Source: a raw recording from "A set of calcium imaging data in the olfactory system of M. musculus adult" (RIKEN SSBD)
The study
Two-photon GCaMP imaging in living adult mice of sensory neurons, their axon terminals in olfactory bulb glomeruli, and mitral/tufted cells, comparing activity during nasal airflow and during odors at several dilutions.

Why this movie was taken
It is one recording of many in that collection and was not chosen for what it shows. A tracheotomized mouse expresses GCaMP3 (brighter when calcium rises) in mitral/tufted cells; that the signal is from their dendrites in glomeruli is inferred. Odor: guaiacol 1:1000 (inferred from the file label), for 12 s. Stimulus times are not recorded; onset near 55 s is inferred from other trials of the series, so the end would be near 67 s. Artificial sniffing, one cycle per 0.6 s (inferred). Both panels show the same 425 x 24 µm strip, 0.66 µm per displayed pixel. Top: fluorescence in gray, fixed contrast. Bottom: dF/F against the mean of 48-53 s: black no change, red +30%, yellow +80%, white +150% or more, blue -25%, cyan -50%. It is blurred by 4 µm, and the detector offset is not subtracted. Frames are 0.101 s apart, each the mean of 3 scans, from 48.0 to 75.8 s of an 81 s recording. No motion or bleaching correction, so shifts or slow drifts may not be calcium. No structure is labelled.

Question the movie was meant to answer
Does fluorescence in this strip change around the odor exposure or with the sniff cycle and, if so, where, when and in which direction?

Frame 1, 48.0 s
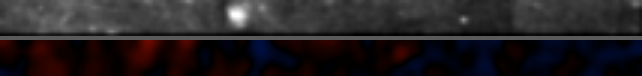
Mitral and tufted cells are the output neurons of the olfactory bulb. Each typically sends an apical dendrite into one glomerulus, where axons of sensory neurons sharing one odorant receptor release glutamate onto it. Local interneurons inhibit both partners, so an odor can raise or lower output activity. GCaMP3 brightens as calcium enters active dendrites, but it smooths spikes over hundreds of milliseconds. Tracheotomy separates breathing from nasal airflow, so the pump sets the sniff, about every 0.6 s. Other work shows that airflow alone can excite some sensory neurons, which makes sniff-locked activity before odor plausible. Guaiacol then tests which dendrites respond beyond that rhythm.

The circuit is now at pre-odor baseline, about 7 s before the inferred onset. Diffuse, mottled fluorescence fits a felt of fine dendrites, though no glomerular border is clear. One compact bright body roughly 10 µm across could be a cell body or a thick dendrite, and its brightness may reflect high expression rather than activity. Tissue toward one end sits slightly above its baseline mean and much of the other end slightly below. These weak deviations could be a sniff phase, spontaneous activity, noise or slow drift, and a single frame cannot separate them.

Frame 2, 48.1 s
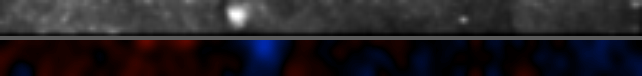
The dendrites remain at pre-odor baseline, and the one local change is a dip in the tissue beside the bright body, which deepens within 0.1 s from about 2% to about 9% below its mean, and further at its centre. This tissue already holds calcium at rest, so a brief pause in its input could lower the signal by that much. The trough of an airflow-driven rhythm is therefore a fair reading, and it would have to recur about every 0.6 s. The alternative is a small process slipping partly out of focus with a heartbeat or brain pulsation, since no motion correction was applied. The bright body next to it shifts by only about 0.2 µm, within its usual jitter, so nothing yet favors movement; a single dip could also be noise.

Elsewhere the two ends keep their weak opposite offsets, while the finer patches within them rearrange from frame to frame. That favors noise for the patches and slow drift or a slow change in activity for the offsets, though 0.1 s covers only a sixth of a sniff.

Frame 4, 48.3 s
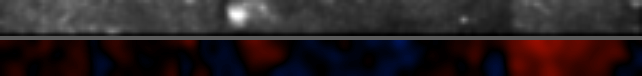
Mitral and tufted dendrites in one stretch near the dimmer end have probably just fired together. Over about 65 µm, fluorescence jumps within 0.1 s from at or slightly below its mean to about 14% above near a step in resting brightness and 6-8% farther out. Mouse glomeruli have a median effective diameter of about 78 µm (PMC12686850), so this width would fit one of them. The rise then holds across the patch rather than spreading along the strip. It stops at a sharp edge that is also the step in resting brightness, so a glomerular border, not clear at first, is now likely here. A fast rise suits calcium entry during a synchronized burst, and with odor still about 7 s away, airflow or spontaneous drive is the likely source.

The process beside the bright body recovers at the same time, from about 9% below its mean to 3-6% above. The bright body and small spot hold position, so its earlier dip is better read as a trough between bursts than as focal slip. Shared sniff drive would predict another rise in both places near 48.9 s.

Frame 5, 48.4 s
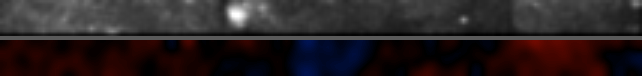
The dendrites that brightened together are already losing signal, as if the burst was brief and calcium is being cleared. Their patch falls from about 13% to 8% above its mean near the brightness step and from 8% to 6% farther out. A burst confined to one part of a sniff would fade like this, though noise could account for part of so small a change. The rise does not cross the step, beyond which the tissue stays within its usual noise, so the border seen 0.1 s ago still holds.

Beyond the bright body, scattered dips gather into one stretch about 50 µm wide, about 4% below its mean overall and deeper in places, while its neighbours return to baseline or slightly above. These dendrites may be in the trough of their own sniff cycle, or interneurons may be inhibiting them; a single frame cannot tell these from noise. The process beside the bright body is back near its mean. Only repetition about 0.6 s apart would tie either patch to airflow.

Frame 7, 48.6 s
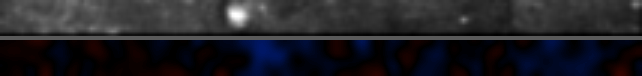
The dendrites past the brightness step have lost the whole of their brief rise, falling from about 8% above their mean to near it in 0.1 s, then to about 3% below. The process beside the bright body falls with them, from its mean to about 7% below. Two places more than 150 µm apart thus rose together at 48.3 s and are now low together, as expected if one sniff times sensory input to both. Each step is only a few percent of the resting signal, which calcium clearance after a short burst can supply, so tissue movement is not needed. The wide stretch at the opposite end only drifts from about 3% above its mean to near it, without a clear burst.

The process dipped by a similar amount about 0.5 s earlier, close to one sniff period. Airflow-locked firing is therefore the leading reading for both places, although one cycle cannot exclude noise or pulsation. The brightness step remains a likely glomerular border, because the rise stopped there.

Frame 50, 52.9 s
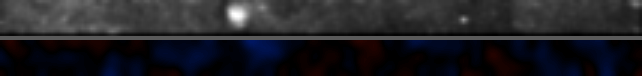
Before any odor, two groups of dendrites are already pulsing with the sniff. Since 48.3 s, the patch past the brightness step has risen and fallen about every 0.6 s, by roughly 5% either side of its mean. The process beside the bright body, more than 150 µm away, does the same at the same phase with slightly larger swings. In the cycle just seen, both peak together about 0.4 s ago and reach a trough 0.1 s ago, at 6-10% below their means. Airflow through the nose probably drives sensory neurons feeding these two sites: under artificial sniffing or continuous airflow, earlier studies found airflow responses in about half of all glomeruli (review in PMC13116878).

Movement explains this less well. The bright body's position along the strip does not follow the rhythm, and the pulsing stops at the brightness step, as expected for one glomerulus. The wide stretch on the other side of the bright body shows no such rhythm, so its inputs seem insensitive to airflow or too weakly driven to detect. None of these pulses has grown into a lasting response, about 2 s before the inferred odor onset.

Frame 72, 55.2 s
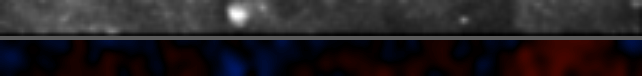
The mitral and tufted dendrites past the brightness step are still giving airflow-locked bursts. Their patch, about 60 µm wide, goes from about 4% below its mean to 7-9% above in 0.2-0.3 s, peaking near 54.9 s. That is one sniff period after its previous peak and no larger than earlier bursts. The process beside the bright body rises with it, from about 8% below to 7% above, and has already fallen to about 3% below.

The patch past the step has not dropped as far: where earlier troughs reached 0-10% below its mean, it now stays about 5% above. This could be the first trace of guaiacol, extra airflow drive or noise, and one trough cannot separate them. The wide stretch beyond the bright body and the middle zone show no comparable change, so no strong odor response has begun.

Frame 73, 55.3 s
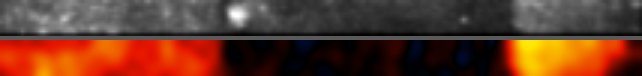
Two separate groups of mitral and tufted dendrites now take up calcium almost together, probably as the first odor-laden sniff arrives. Within 0.1 s, the patch past the brightness step goes from about 5% above its mean to about 70% near the step and 45% farther out. About 145 µm of tissue at the opposite end, up to the bright body, jumps from baseline to roughly 35-40%. This is far larger than any airflow burst so far, and it begins on schedule, where the next burst was due. It also agrees with the inferred onset of guaiacol, but that onset was itself inferred from signals like this one, so the match is not independent.

The roughly 190 µm between them stays near baseline, and the bright body and small spot hold position and brightness, so movement or a light artifact is unlikely. Selective input fits: guaiacol probably activates receptors feeding some glomeruli and not others. The patch past the step already answered airflow, whereas the wide group did not, so odor recruits dendrites that airflow alone left quiet. The wide group could hold more than one glomerulus, since single glomeruli usually measure under 100 µm (PMC12686850). Whether the response persists across sniffs is still untested.

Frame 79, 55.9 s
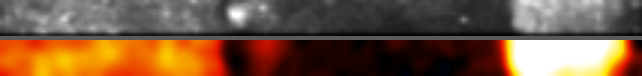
The odor-driven dendrites now answer in different ways. Calcium in the wide group peaks near 70-85% above its mean within 0.2 s, falls to roughly 35-45% by 55.8 s, then climbs again. The two rises are about 0.6 s apart, as expected if each sniff brings a fresh volley of sensory input. The patch past the step instead climbs to 150% or more and stays there through that trough. Its raw fluorescence, which does not saturate, is also flat from 55.7 to 55.9 s, so its airflow rhythm is really lost at this peak. Stronger or longer firing probably outpaces calcium clearance, although saturation of the indicator could contribute.

A third piece, about 20 µm wide on the quiet side of the bright body, is the process that pulsed with airflow before odor. It starts 0.1 s late, peaks near 33% and is still falling as the wide group rises. Its odor input may be weaker or slower. My quiet middle zone was therefore too broad, although the rest stays near baseline.

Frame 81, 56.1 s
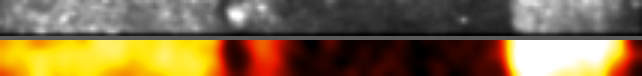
The wide group of dendrites completes a second calcium rise, probably driven by a second odor-laden sniff. It goes from roughly 40-60% above its mean to about 80-90% within 0.1 s, then levels off. This peak comes about 0.6 s after the first and is about as high, so the response neither adapts nor builds much over two sniffs.

The narrow piece beside the bright body now recovers too, from about 20% to roughly 35%, and is still creeping toward 40% after the wide group has flattened. Having lagged on both sniffs, it probably belongs to a separate unit with slower or later input rather than to the wide group's edge. The bright body between them stays near baseline, so its calcium seems uncoupled from both, although its high resting fluorescence would shrink any percentage change.

The patch past the step stays mostly above 150%, with a small retreat at one margin too slight to call decay. The middle zone remains near baseline, which supports selective activation.

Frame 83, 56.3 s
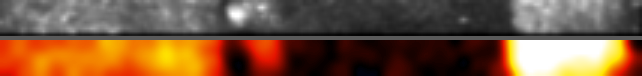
The wide group of dendrites is shedding calcium again, probably because its second odor-driven volley has ended and the sniff has entered a phase of weaker input. Its signal slips from about 85-90% above its mean to 70-80% in 0.1 s, then to roughly 50-65%, repeating the fall that followed the first peak. Pumps and buffers clearing calcium would suffice; local inhibition may help cut firing short, but fluorescence cannot show that.

The fall is uneven: tissue far from the bright body sinks to about 50% on average, and to 40% in places, while tissue nearer that body stays near 65%. This makes more than one glomerulus, or dendrites with different firing durations, more plausible within the group.

The narrow piece holds at 35% for 0.1 s after its larger neighbour has begun to fall, then slips to about 28%, strengthening the case for a separate, later unit. The patch past the step remains mostly near or above 150%, but its raw fluorescence has dropped by about a tenth since 55.8 s. It has done so steadily, without following the wide group's second rise, so the strongest response is already waning. The middle zone stays near baseline.

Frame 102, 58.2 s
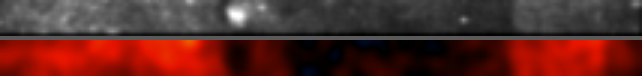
The two groups of dendrites have parted ways: the strongest responder is switching off while the wide group keeps answering each sniff. Calcium past the brightness step has fallen from above 150% to roughly 23-25% over its mean. It sinks through the whole last sniff without rebounding, even as the wide group climbs from about 30% to 65-70% and returns. Guaiacol is therefore probably still arriving, and the wide group's low level now is a sniff trough, not adaptation.

Loss confined to the most strongly driven unit suggests desensitization or depolarization block of its sensory neurons, or inhibition recruited within its glomerulus; output fluorescence cannot separate these. In other work, weaker glomerular responses after prolonged odor were traced mostly to adaptation in the periphery (PMC4585128). The fall is not perfectly smooth: it slows briefly about 0.6 s apart, just after the wide group's peaks. A weak sniff-timed input may therefore still reach these dendrites.

The narrow piece still rises to about 30% and falls again, peaking slightly after the wide group, so its lag persists. The middle zone stays near baseline.

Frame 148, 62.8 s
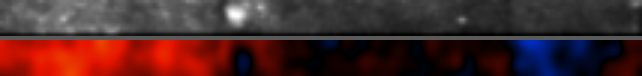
The strongest responder has gone from excitation to suppression while guaiacol is probably still present. Dendrites past the brightness step now sit below their pre-odor mean, by about 10% near the step and 3-5% farther out. They have been below it since about 59.4 s. Their pre-odor airflow rhythm, about 10% from trough to peak, has shrunk to under 2%, although the wide group shows that sniffing continues. These dendrites have therefore lost ongoing sniff-driven activity, probably because their sensory neurons are silenced by strong drive or because local inhibition holds them down; an after-hyperpolarization could add to this. The middle zone remains near baseline, so general bleaching is unlikely. Tissue has drifted along the strip by only about half a micron, too little to explain the loss.

The wide group still follows each sniff, but more weakly: its last cycle rose from about 10-15% to 54% far from the bright body and 39% near it. Adaptation is therefore not confined to the strongest unit, as I wrote at 58.2 s, and its unevenness supports more than one unit in this group. The narrow piece peaks lower, near 15%, and its lag has shrunk to well under 0.1 s on average. One side of the bright body stays dimmer; the slow drift explains this better than inhibition.

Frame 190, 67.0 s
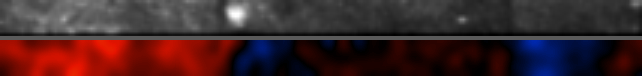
Guaiacol is probably still reaching the sensory neurons, because the wide group still takes up calcium with each sniff, close to the inferred end of the odor. Its last cycle climbed from roughly 11-16% above the pre-odor mean to 47% far from the bright body and 38% nearer it, within 0.1-0.2 s, then fell back. The peak is only a little lower than 4 s ago, so adaptation is slow here.

The narrow piece beside the bright body has lost its odor-driven elevation but not its sniff rhythm. It swings from about 9% below its mean to 1-2% below and back, nearly as widely as with airflow alone before odor. Its peak no longer lags the wide group's, so the late odor-driven component has probably faded while airflow drive remains; local inhibition may lower its mean. This dimming adjoins the bright body's dim side, so displacement could contribute to the level but not to the sniff-timed swings. The strongest responder remains about 10% low near the step and 3-5% low farther out, without a clear ripple. The middle zone stays near baseline, which argues against general bleaching.

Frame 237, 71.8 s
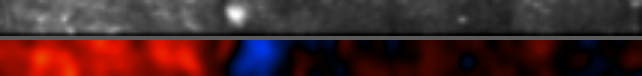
The wide group of dendrites still takes up calcium with each sniff about 5 s after the inferred odor end, but more weakly. Its peaks fell within two sniffs from about 41% above the pre-odor mean at 66.8 s to 24% at 68.0 s, and have since regrown to about 32%. The fall comes 12-13 s after the response began and recurs at about the same time in other trials of the series, so it probably marks the end of the 12 s exposure. Guaiacol lingering in the nasal cavity may drive the rest, because airflow alone produced no clear rhythm here before odor. Roughly 12 µm beside the bright body now barely responds, suggesting that these dendrites belong to another unit or receive more inhibition.

The strongest responder is emerging from suppression. It starts the sniff about 5% low, then rises with the wide group to 15-18% above its mean near the step and about 7% farther away. Its peaks have climbed with each sniff since about 70 s. Returning sensory input or waning inhibition could do this.

The narrow piece has instead deepened to about 12-15% below its mean and has lost its sniff rhythm, including the airflow swings it had before odor. Loss of input or persistent inhibition is plausible. The bright body has hardly moved since 67 s, so drift along the strip does not explain this deepening, though a focus change could.

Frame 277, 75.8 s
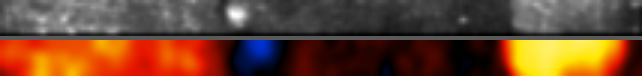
The strongest responder has come back as a sniff-following unit, confirming the recovery suspected at 71.8 s. Its peaks have grown over successive sniffs, from about 11% at 71.6 s to 35% at 72.8 s and 81% at 75.2 s. Over the last cycle, calcium past the brightness step falls from 75-90% above the pre-odor mean to 25-35%, then rebounds within 0.2 s to 75-95%. The wide group turns at the same moment, from about 10-12% to 40-50%, so both probably receive the same airflow-timed input.

This return, about 9 s after the inferred odor end, suggests that guaiacol is washing out. High concentration may have blocked or desensitized the most sensitive sensory neurons, and a falling dose now lets them fire on each sniff. The swings are several times larger than the airflow rhythm before odor, so residual odor is probably driving them. Waning inhibition within the glomerulus could also contribute, but rebound alone explains the sniff rhythm less well.

The narrow piece remains about 10-13% low without a clear ripple. Most of the middle zone stays near baseline, but the 35 µm or so beyond the narrow piece now pulses weakly, up to about 8%, peaking when the two groups are low or just starting to rise. A glomerulus receiving airflow at another sniff phase, or inhibited by its neighbours on each sniff, could do this. The strongest responder's extent, about 60-65 µm, fits one glomerulus.

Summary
Mitral and tufted cell dendrites receive glutamate from sensory axons in glomeruli, while local interneurons inhibit both partners. From 48.0 to about 55.2 s two sites already pulsed with the sniff, in phase and every 0.6 s: the patch past the brightness step and the narrow piece beside the bright body, each by about 5-6% either side of its mean. The wide group showed no such rhythm. At 55.3 s, near the inferred guaiacol onset, the wide group and the patch past the step took up calcium while most tissue between them stayed near baseline.

The wide group rose and fell every 0.6 s. Its peaks were first about 75-85% above its mean, shrank to about 41% by 66.8 s, dropped to 24-29% at 68-70 s and regrew to about 42% at 75.2 s. The strongest responder exceeded 150%, fell to about 24% by 58.2 s, and from about 59.4 s sat 5-10% below baseline with its airflow rhythm nearly gone. From about 70.5 s its sniff-timed peaks grew over successive sniffs to 75-95% at 75.8 s. The narrow piece was excited to about 35%, then declined to 12-15% below its mean and lost its rhythm by about 70 s. Different receptor inputs, adaptation and local inhibition probably explain these separate time courses.

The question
Yes: fluorescence changes around the inferred odor exposure and with the inferred sniff period. Before odor, airflow-locked pulses of about 10% from trough to peak are present in the later strongest responder and in the narrow piece, and other trials of the series repeat this. Both large groups rise from 55.3 s (see 55.9 s). The wide group then repeats at 0.6 s throughout. The strongest responder rises, falls below baseline (62.8 s) and returns (75.8 s); the narrow piece goes from a rise to a decrease. Most of the middle zone barely changes; the 35 µm or so beyond the narrow piece carries a weak pulse of about 2-3% either side of its mean, clearest after 68 s and out of phase with the two groups.

The movie clearly answers where and in which direction, but only partly when, because odor and sniff times were not recorded. The onset was inferred from such signals, so its agreement with the response is not independent. Tissue drifted along the strip by 0.5-0.8 µm, which can dim one side of the bright body but is too little to explain the strongest responder's suppression. Changes in depth cannot be excluded.

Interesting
1. The strongest responder is suppressed, loses even its airflow rhythm, then returns about 9 s after the inferred odor end. Too much odor may silence its sensory neurons until the dose falls; inhibition is an alternative. In other work, glomerular habituation after prolonged odor was mostly peripheral (PMC4585128). I am confident of the sequence, which other trials repeat, not of the cause. A dilution series, with sensory terminals and output dendrites imaged together, would test this.

2. The wide group's peaks drop between 67 and 68 s, then regrow. The drop comes 12-13 s after the response began and recurs in other trials, so it probably marks the end of odor delivery. The regrowth could be sensory neurons recovering from adaptation, or inhibition waning, while residual guaiacol lingers. I am confident of the drop and unsure why the peaks regrow. Recorded valve, odor and pressure signals would help.

3. Odor changes sniff timing. The narrow piece lags the wide group by about 0.07 s early in the odor, and the lag shrinks to nothing by about 65 s. The strongest responder peaks in step with the narrow piece before odor, but when it returns it peaks about 0.07 s earlier in the cycle than it did with airflow alone. Other trials show the same shifts, so they are unlikely to be noise, although each is under one frame. Odor and airflow may excite the same sensory neurons at different moments of the sniff, or inhibition may reshape the burst. Faster imaging with local inhibition blocked would test it.

